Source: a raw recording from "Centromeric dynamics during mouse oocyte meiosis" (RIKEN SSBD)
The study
Confocal time-lapses of mouse oocytes in meiosis, concerned with SUMO, PIAS ligases, Sgo2 and PP2A at centromeres, and with centromeric cohesion. Other recordings use Sgo2-/- oocytes, or CENP-C fused to the SUMO ligase PIAS1 or its dominant-negative C350S form.

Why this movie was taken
It shows an Sgo2+/+ oocyte expressing mNeonGreen-CENP-C with no PIAS1 attached, so it is probably a comparison for those conditions (inferred). It is one of two recordings in the session, probably consecutive parts. Left panel: maximum projection of 21 planes 1.2 µm apart; green is mNeonGreen-CENP-C (kinetochores), magenta is H2B-mCherry (chromosomes). Right panel: transmitted light, middle plane only. The field is 30 µm wide. 243 frames, about 1.81 min apart, cover 0 to 437.5 min; the stage at the first frame is not recorded. Depth is lost in the projection. Whole-field jumps are probably microscope re-centring. Images are smoothed, with gamma 0.8 and fixed contrast per channel; bleaching is uncorrected, so fading need not be biological. Five frames are missing and black.

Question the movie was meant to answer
How do the chromosomes and the CENP-C signal change in arrangement and position during the recorded part of meiosis, if at all, and when?

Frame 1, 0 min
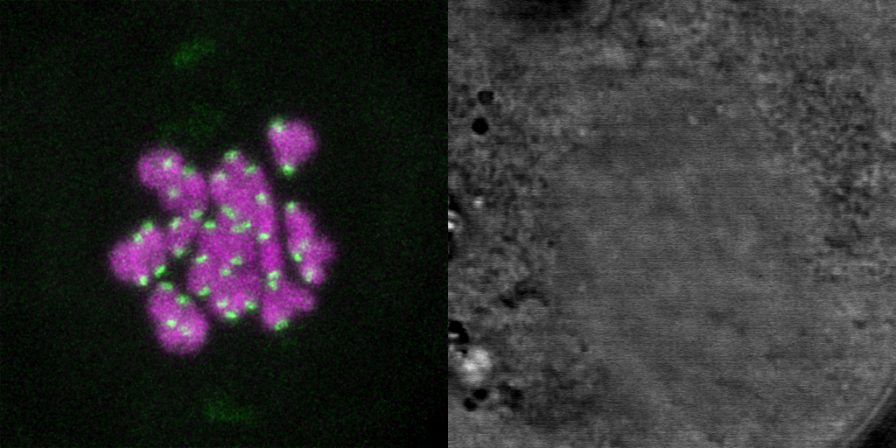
The mouse oocyte carries its genome through two divisions without an intervening S phase. In meiosis I, each of 20 bivalents holds two homologs together through crossovers and arm cohesion. Each homolog's two sister kinetochores normally act as one unit, so homologs separate while sisters stay together. In other work, Sgo2 recruits PP2A to keep centromeric cohesin from being cleaved by separase until meiosis II. This oocyte has Sgo2 and untethered CENP-C, so it probably provides the normal course of events against which SUMO-ligase targeting can be judged. CENP-C marks the inner kinetochore, while H2B marks the chromosomes.

The oocyte is already past nuclear envelope breakdown: its chromosomes are condensed, and no nuclear boundary remains in the granule-poor cytoplasm. Several dozen CENP-C foci, many at opposite ends of chromatin bodies, fit bivalents better than the close sister pairs of meiosis II. The bivalents form a loose cluster with outliers rather than a tight plate, suggesting prometaphase I. Two faint patches in the CENP-C channel flank the cluster about 24 µm apart, perhaps spindle poles. One outlying bivalent points its kinetochores roughly toward them, consistent with a bipolar spindle, although microtubules are unlabelled and attachment cannot be judged.

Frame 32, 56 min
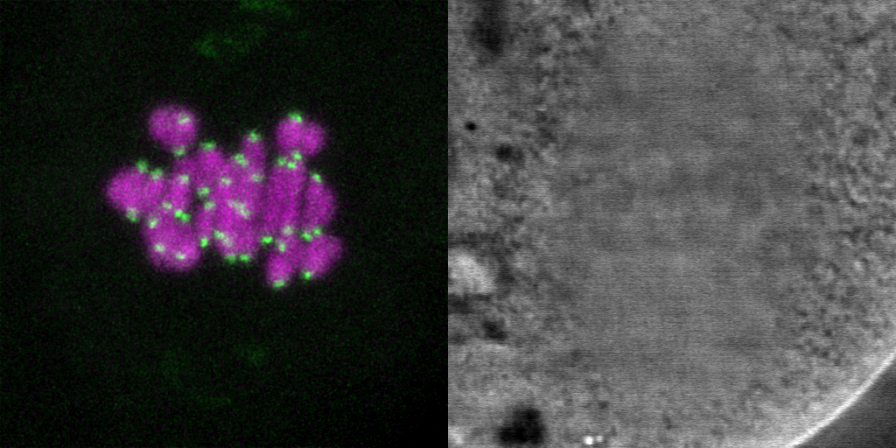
The bivalents are congressing: over 56 min the loose cluster becomes a broad, ragged band, probably as the spindle balances forces on paired homologs. The chromosome mass shortens from about 16 to 12 µm between the presumed poles while its breadth stays near 16 µm, with most shortening after 18 min. The outlier with opposed kinetochores closes on the group by 18–29 min. Another, on the opposite side, is drawn in by 47 min, but a bivalent nearer one pole still lags, so this remains prometaphase.

Many bivalents now lie along the pole-to-pole axis with CENP-C toward both ends, suggesting growing biorientation. Homologs stay joined, and many CENP-C foci are close doublets, probably sister kinetochores. Uneven flattening, including slight broadening after 47 min, could partly reflect spindle rotation in the projection.

The faint flanking patches persist, shift and lie in more than one piece per side, resembling the clustered acentriolar MTOCs of mouse oocyte spindles, although no pole marker confirms this.

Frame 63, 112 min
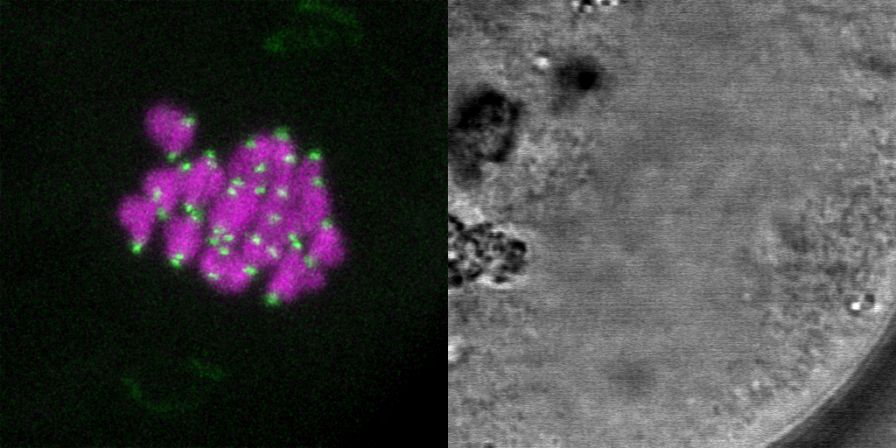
The oocyte holds its bivalents near the spindle equator under balanced but restless forces, without finishing a tight plate. The band is most compact at 74–83 min, about 10 µm between the presumed poles, then loosens. By 94 min gaps open and several elongated bivalents are clearly resolved, with CENP-C at opposite ends, as expected if kinetochores pull homologs apart while arm cohesion and crossovers resist. None has separated, so the oocyte is still in late prometaphase or a loose metaphase I.

Between 83 and 103 min the pole-to-pole axis turns by roughly 30° in projection and the bivalents turn with it, supporting a single rotating spindle. Around the same time the chromosome mass comes about 2 µm closer to the visible cortex, from roughly 18 to 15–16 µm. This could begin the spindle's migration toward the surface, though rolling of the egg would look similar in projection. One peripheral bivalent stands apart by 94 min and farther out at 112 min, yet its CENP-C ends still parallel the axis. It is probably bioriented but imperfectly centred, rather than segregating.

The polar patches now form open arcs, consistent with broad MTOC-ringed poles. CENP-C remains focal at the kinetochores.

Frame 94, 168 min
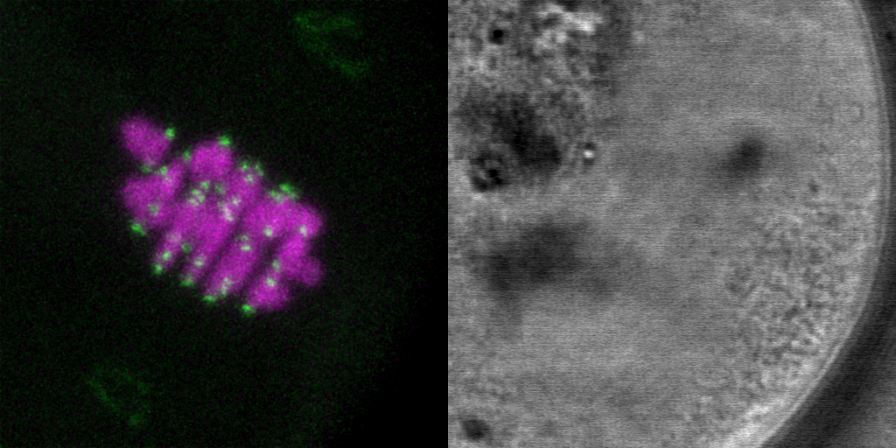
The oocyte has reached metaphase I. By 130 min most bivalents line up in a plate about 8 µm thick along the spindle axis, with CENP-C in rows along both poleward faces. Homologous kinetochores therefore probably face opposite poles, while intact arm cohesion and crossovers keep every pair joined.

The spindle then turns about 15° by 168 min, and the plate turns with it. The rotation brings one presumed pole visibly closer to the cortex, possibly an early step toward asymmetric division, though the chromosomes themselves make no clear approach.

The presumed poles are flat bands at 130–159 min and partly open again at 168 min, as CENP-C foci reappear inside the plate, so the spindle is probably tilting in depth. The loosening I described at 94–112 min may partly have been such a tilt.

The peripheral bivalent stays at the plate's edge, its kinetochores facing inward and its arms bulging outward, as expected beside a crowded spindle. No anaphase has begun.

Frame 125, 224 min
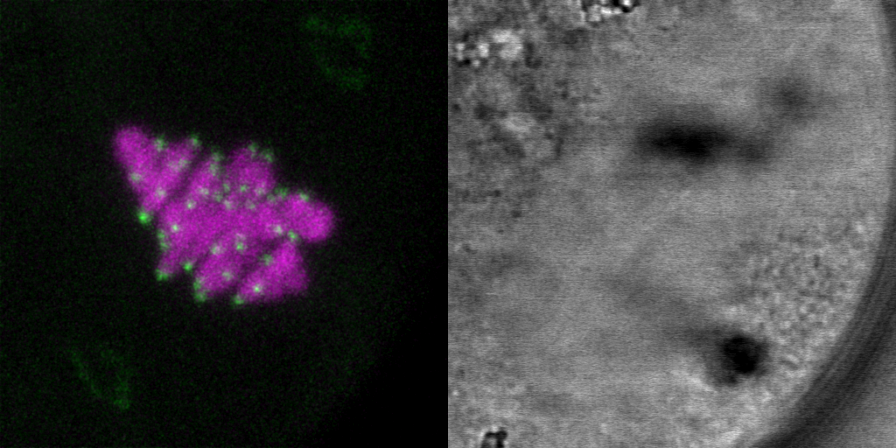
The oocyte stays in metaphase I. Its bivalents remain near the equator under tension while the whole spindle rocks. CENP-C foci persist along both poleward faces and chromatin bridges the space between them, so homologs have not separated.

One bivalent extends beyond the plate toward the pole farther from the cortex at 195 min, but no comparable protrusion remains by 206 min. This was probably an uneven pull that was rebalanced, or a tilt that changed its projection, not early anaphase.

The presumed poles stay about 27 µm apart in projection while their axis swings roughly 20° between 195 and 206 min, then largely swings back by 224 min, with the plate following. The chromosomes make no sustained approach to the cortex, so the reorientation I suggested at 168 min as an early step toward asymmetric division looks more like rocking.

In mouse oocytes, metaphase I typically lasts hours while attachments mature and APC/C activity rises. This plateau fits that, although neither process is reported here.

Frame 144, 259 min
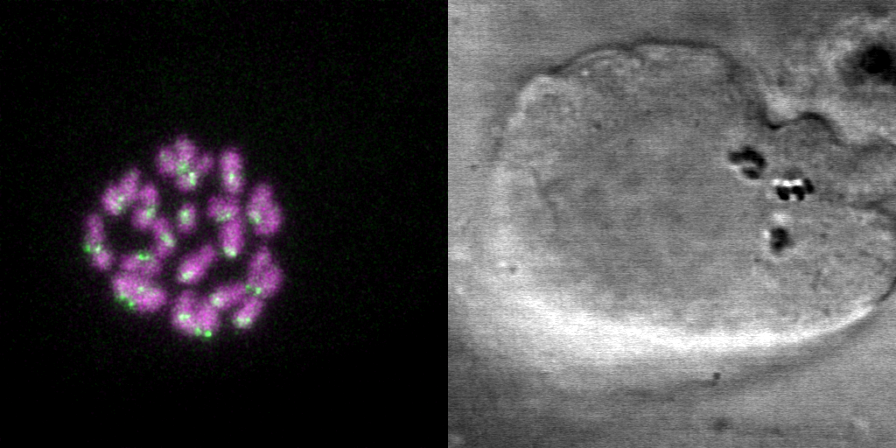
The oocyte has entered anaphase I: homologs separate while sister chromatids stay together. The bivalents still form one plate at 237 min, stretch along the spindle axis at 239 min, and by 240–242 min have come apart. The two sets' centres, about 8–9 µm apart in projection at 242 min, reach about 13 µm by 248 min, roughly 0.8 µm/min, and then nearly stop. CENP-C leads toward opposite poles and the arms trail, so kinetochore pulling and spindle elongation probably drive the movement after APC/C-activated separase cleaves arm cohesin. Each set holds roughly 20 bodies, many double-lobed or V-shaped with CENP-C foci close together, as expected if Sgo2-PP2A protects centromeric cohesin.

From 248 to 255 min the set that moved away from the visible cortex rounds into a ring without losing projected area, so it is probably turning face-on rather than compacting. Its partner dims and is gone by 257 min, as the imaged stack moves: the diffuse cytoplasmic CENP-C signal also falls to about a third by 259 min, as if much of the stack now lies outside the main oocyte cytoplasm. The ring, about 13–14 µm across, sits within a rounded, cleft membrane that could be the nascent polar body, although a glancing section through the oocyte is not excluded. The polar patches fade at 239 min and are lost by 242 min, through dispersal or displacement.

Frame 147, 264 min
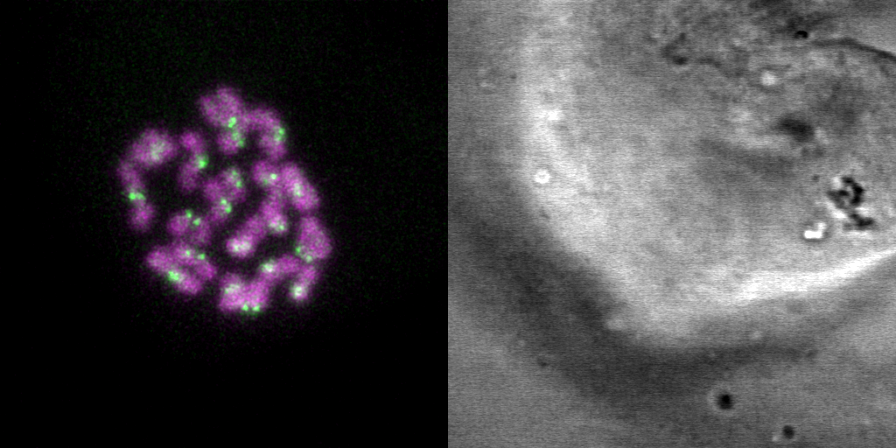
The separated set of dyads now spreads slightly, widening from about 14 to 15–16 µm in projection, with most chromosomes keeping their neighbours. Gaps between chromatin bodies open, and many bodies show paired CENP-C foci under a micron apart inside one V- or cross-shaped mass. These are probably sister kinetochores still held together, which fits protected pericentromeric cohesion with Sgo2 present, though no cohesin is labelled. In other mouse oocytes, sister kinetochores split within each dyad by late telophase I while pericentromeric cohesion persists, preparing for meiosis II (PMC8629431), so clear doublets need not mean lost cohesion.

The flat, ring-like arrangement suggests we are looking along the spindle axis at one anaphase or telophase I set, with its partner above or below the imaged stack.

The cell outline and its clefts shift greatly within 5 min while the dyads hold their pattern. The transmitted plane is probably cutting a different level as the oocyte or field moves, so cytokinesis and polar-body fate cannot be judged here.

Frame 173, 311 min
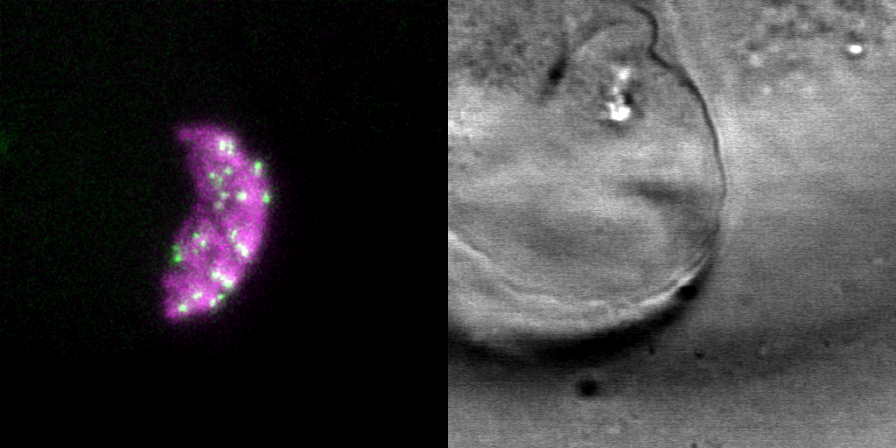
The dyad set turns edge-on and lies along a cell's curved edge without visibly reorganising into a new spindle. Its length eases from about 15–16 to 13.5 µm while its width falls far more, from about 13 to 7 µm. Overlap starts on the side facing the cell outline and ends with the opposite dyads folding in. This looks mainly like tilting of a bowl-shaped sheet, rather than decondensation or condensation, though some telophase clustering may shorten the set and blur the chromosome boundaries by 311 min.

The crescent's convex face follows the clear cytoplasm's tightly curved edge, which suits a polar body or cortical bulge better than the broad side of an 80 µm oocyte. The single transmitted plane cannot prove which.

CENP-C foci stay sharp. One peripheral dyad keeps two foci about 1 µm apart between its chromatin lobes, so its sisters probably remain paired. A faint CENP-C-channel patch at the field's edge, on the concave side from 304 min, could be a spindle pole or part of the partner set.

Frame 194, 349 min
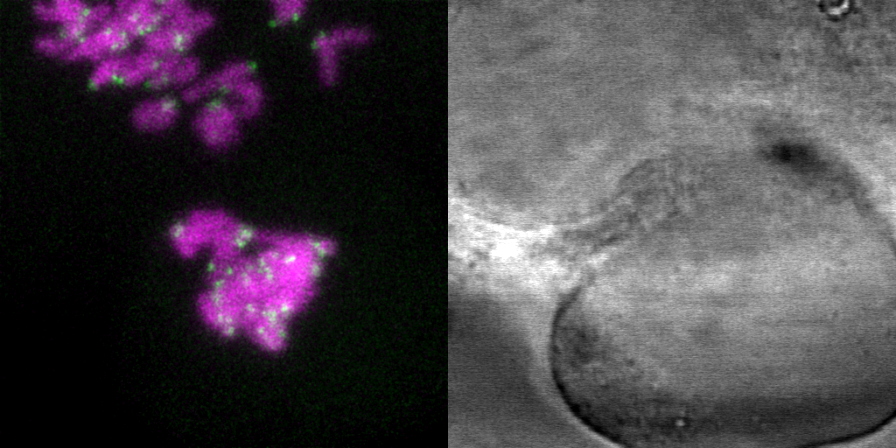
The oocyte and its first polar body now hold the two products of meiosis I. The crescent I followed lies in a rounded, clear cell about 24 µm across, most of whose outline is visible by 343 min. This supports the polar-body reading, although the single optical plane cannot prove that cytokinesis is complete. The second chromosome set starts to enter at 338–342 min and is largely visible by 349 min, on the larger granular side of the boundary, as the diffuse cytoplasmic CENP-C signal also returns. It is probably the oocyte's set, brought back partly by a field shift.

The two sets look different. The polar-body chromatin shortens from about 13.5 to 11 µm by 343 min and stays clumped, through turning, clustering or both. The oocyte's chromosomes remain individually resolved. One splays its arms into a V, with CENP-C near the apex, as expected of a dyad that has lost arm cohesion but kept its centromeres joined. These dyads, several scattered from the main group, probably belong to prometaphase II, but no spindle is labelled.

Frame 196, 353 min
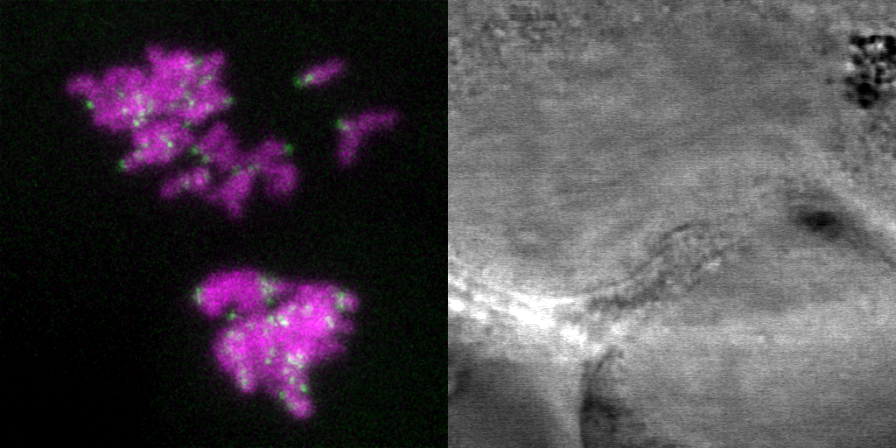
The oocyte's dyads are still unaligned, which fits early prometaphase II. Both sets shift several µm together with the cell boundary, so most of this motion belongs to the field or the whole egg. It brings the oocyte's full set into view: a main cluster, a looser group beside it, and two dyads well off to one side.

The two stragglers show telocentric mouse chromosomes clearly. One is a rod with CENP-C at one end and the other a V with CENP-C at its apex, so sister centromeres probably remain joined. Both point their centromeres toward the group, as if kinetochore pulling could draw them in. After the shared shift is removed, the V stays put, while the rod's centromere end moves out by roughly 2 µm at 351 min and comes back by 353 min. It gains nothing over the 4 min, but the excursion suggests forces already act on it, unless tilt produced it.

The looser group rearranges and its arms splay, through spindle forces or tilting. The polar-body chromatin stays clumped, but one projection lengthens slightly, so it is probably still turning and its chromosomes have not clearly decondensed.

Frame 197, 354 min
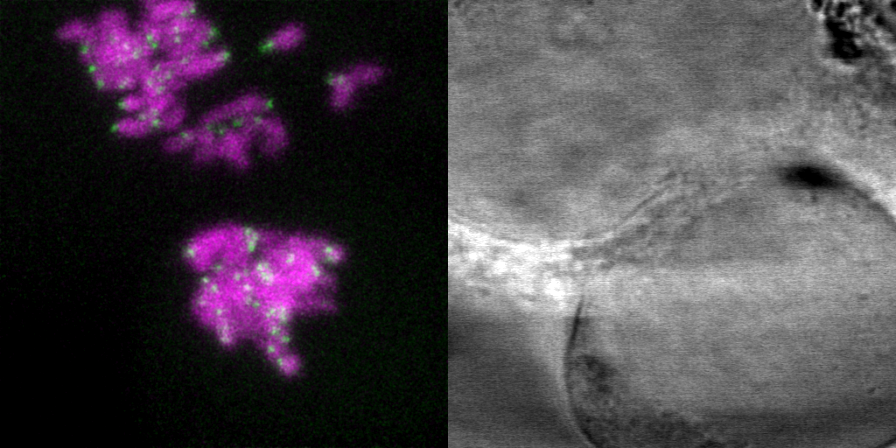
The oocyte is now drawing in one of its two outlying dyads, the clearest sign so far of an active prometaphase II spindle. After allowing for the shared shift of about 3 µm that moves the polar body and both chromosome sets, the rod-shaped dyad closes its gap to the main cluster from about 5 to 3 µm in one frame interval, roughly 1 µm/min. Its CENP-C end leads and the arms trail, which suggests a kinetochore pulled along microtubules, probably by a motor such as dynein, although neither is labelled and depth is lost.

The V-shaped dyad does not follow, so its kinetochores probably lack the same pull. Its arms foreshorten slightly, probably by tilting. The main cluster's individual dyads are better resolved, with CENP-C foci along both sides, but they form no plate.

The polar-body chromatin keeps its width and stays clumped, with sharp CENP-C foci along its projection. It has not visibly decondensed or formed an organised array.

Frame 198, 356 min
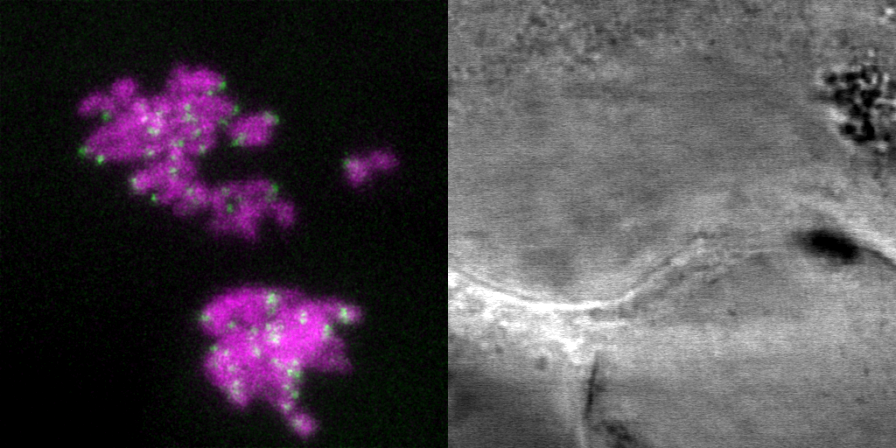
The oocyte has now brought the rod-shaped dyad up to its main chromosome cluster, so prometaphase II congression continues. Once the shared shift of about 4 µm is removed, this dyad moves roughly another 3 µm inward in one frame interval, at least as fast as before, and its chromatin now nearly touches the cluster's edge. CENP-C foci now lie at both its inner and outer ends. The dyad may have swung round on arrival, perhaps as its second sister kinetochore was captured, but a focus from the neighbouring cluster could equally be overlapping it.

The V-shaped dyad still keeps its distance of several µm, so it probably lacks productive attachment. The looser group now appears joined to the main cluster, through gathering or tilting, but there is no plate.

The polar-body chromatin moves with the cell boundary and barely changes shape. The gap between the two sets narrows by only about 1 µm, which may reflect slight turning of the egg.

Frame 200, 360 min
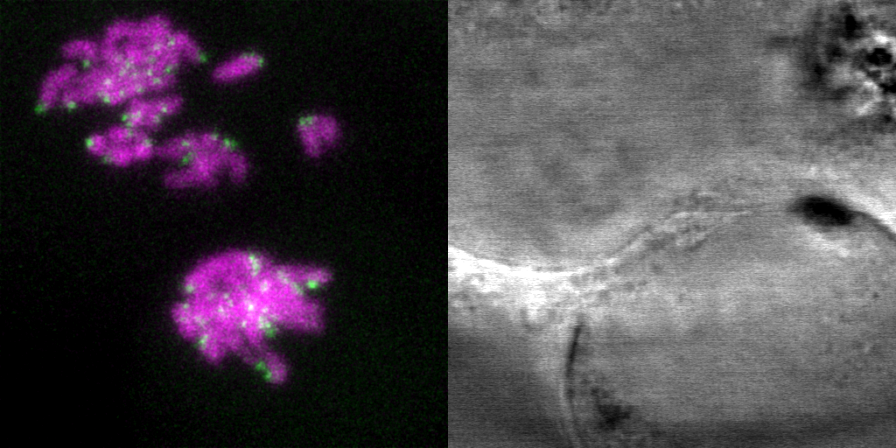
The oocyte's congression reverses locally: the rod-shaped dyad that had reached the main cluster backs away. After the shift shared with the polar body is allowed for, it recedes about 2 µm relative to the cluster, and a gap opens by 358 min and persists. Its CENP-C now sits at the outer end, so the kinetochore end again leads. The dyad probably swung round and is being pulled by microtubules on the other side, as happens while prometaphase attachments are tested and exchanged. Tilting could exaggerate this, and the inner focus I saw at 356 min may have belonged to the cluster.

The oocyte's set as a whole also loosens. Gaps part several dyads from the main cluster, which lies about 2 µm farther from the polar-body chromatin, so the joining at 356 min was transient or overlap. The V-shaped dyad foreshortens, its CENP-C still facing the group, but does not clearly approach. The polar-body chromatin stays clumped and turns slightly.

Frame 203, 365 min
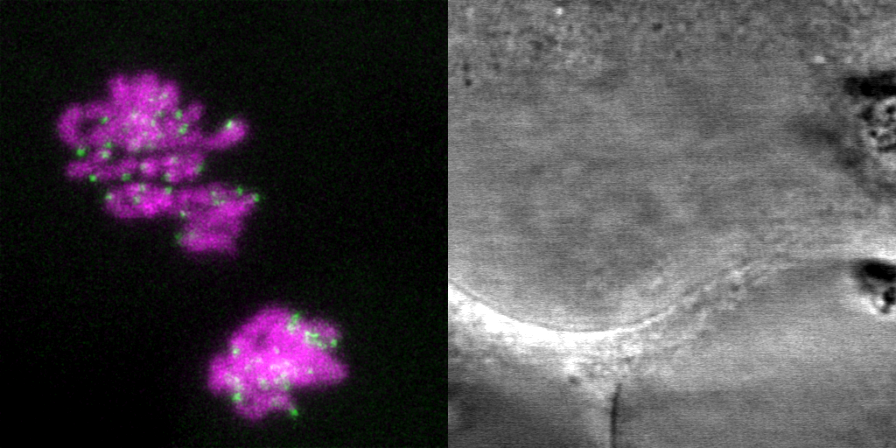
The oocyte now recovers both outlying dyads, so prometaphase II congression resumes. The V-shaped dyad, which I thought lacked productive attachment, moves first. With its CENP-C end leading, it travels about 3 µm toward the other dyads between 360 and 362 min, over 1.5 µm/min after allowing for shared motion. By 363 min it has joined the looser group. A kinetochore newly captured by a microtubule and pulled, probably by dynein, would fit this.

The rod-shaped dyad stays apart until 363 min, then meets the main cluster by 365 min. Its CENP-C remains at the outer end, so its arms lead. The pull I inferred at 360 min has probably been lost or outweighed, though cluster turning or overlap could contribute.

The oocyte's set shrinks from about 20 to 15 µm across and settles into roughly parallel bands with CENP-C foci along them. This suggests growing order, but not yet a plate. The polar-body chromatin's projections shorten, through turning or clustering.

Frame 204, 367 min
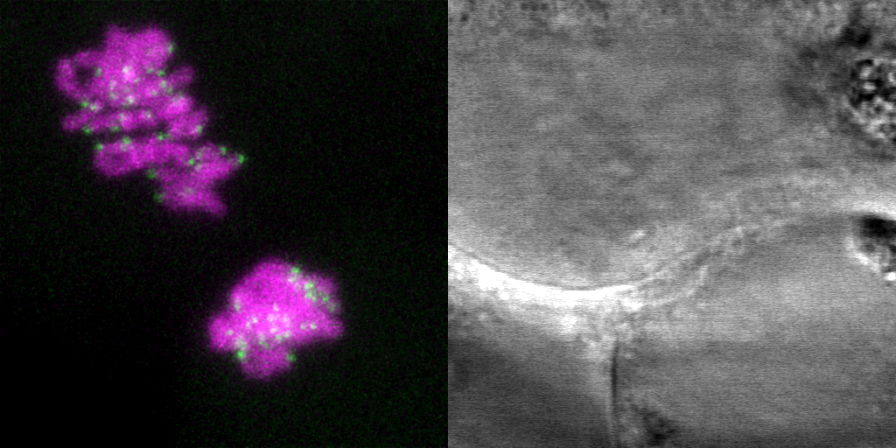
The oocyte finishes gathering its stray dyads, so prometaphase II congression continues. The rod-shaped dyad that still jutted from the main cluster at 365 min no longer stands out. After the roughly 3 µm shift shared by both chromosome sets and the cell boundary is removed, the cluster's edge there lies about 3 µm farther in. The dyad was probably drawn in by its kinetochore microtubules or pushed toward the spindle equator by chromosome-arm forces. It could also have tilted into depth, because its CENP-C can no longer be told apart from its neighbours'.

The other dyads largely keep their places: the parallel bands persist, with CENP-C foci along them, so the order suggested at 365 min is not fleeting. The set remains several bands deep, however, so this is not a metaphase II plate.

The polar-body chromatin keeps its clumped shape and sharp CENP-C foci, with at most slight turning.

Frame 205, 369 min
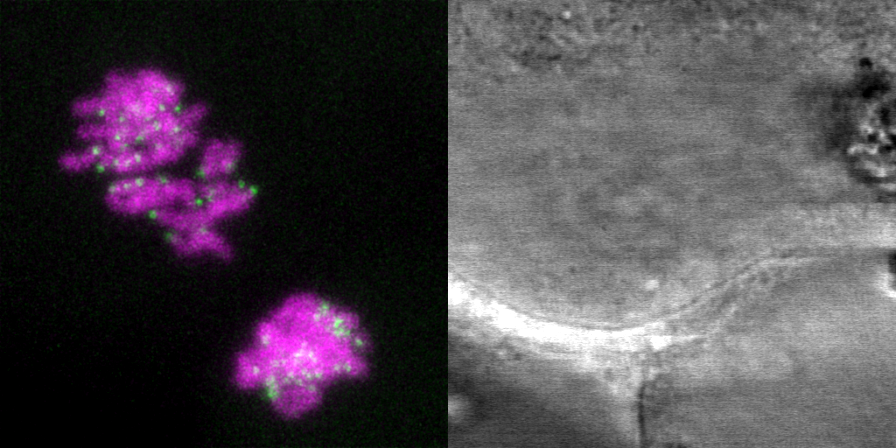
The oocyte's dyads are still rearranging in prometaphase II, so the gathering I called finished at 367 min was premature. Most of the frame's motion is a shift of about 3 µm shared by the cell boundary and both chromosome sets. Beyond it, the main cluster closes up: the open loop of chromatin on its outer side folds in, and the separate band beneath merges with it. Meanwhile, its gap to the group nearer the polar body becomes clearer. One short dyad now stands out beside that gap, with a CENP-C focus at its inward-facing end, but I cannot tell which group released it.

Uneven kinetochore pulling within a still-unsettled spindle probably explains this, although tilting could also merge bands in projection. The set's overall length stays near 15 µm, so there is no net progress toward a plate, and the parallel order noted at 365–367 min now looks less stable.

The polar-body chromatin stays clumped, with its CENP-C pattern largely unchanged.

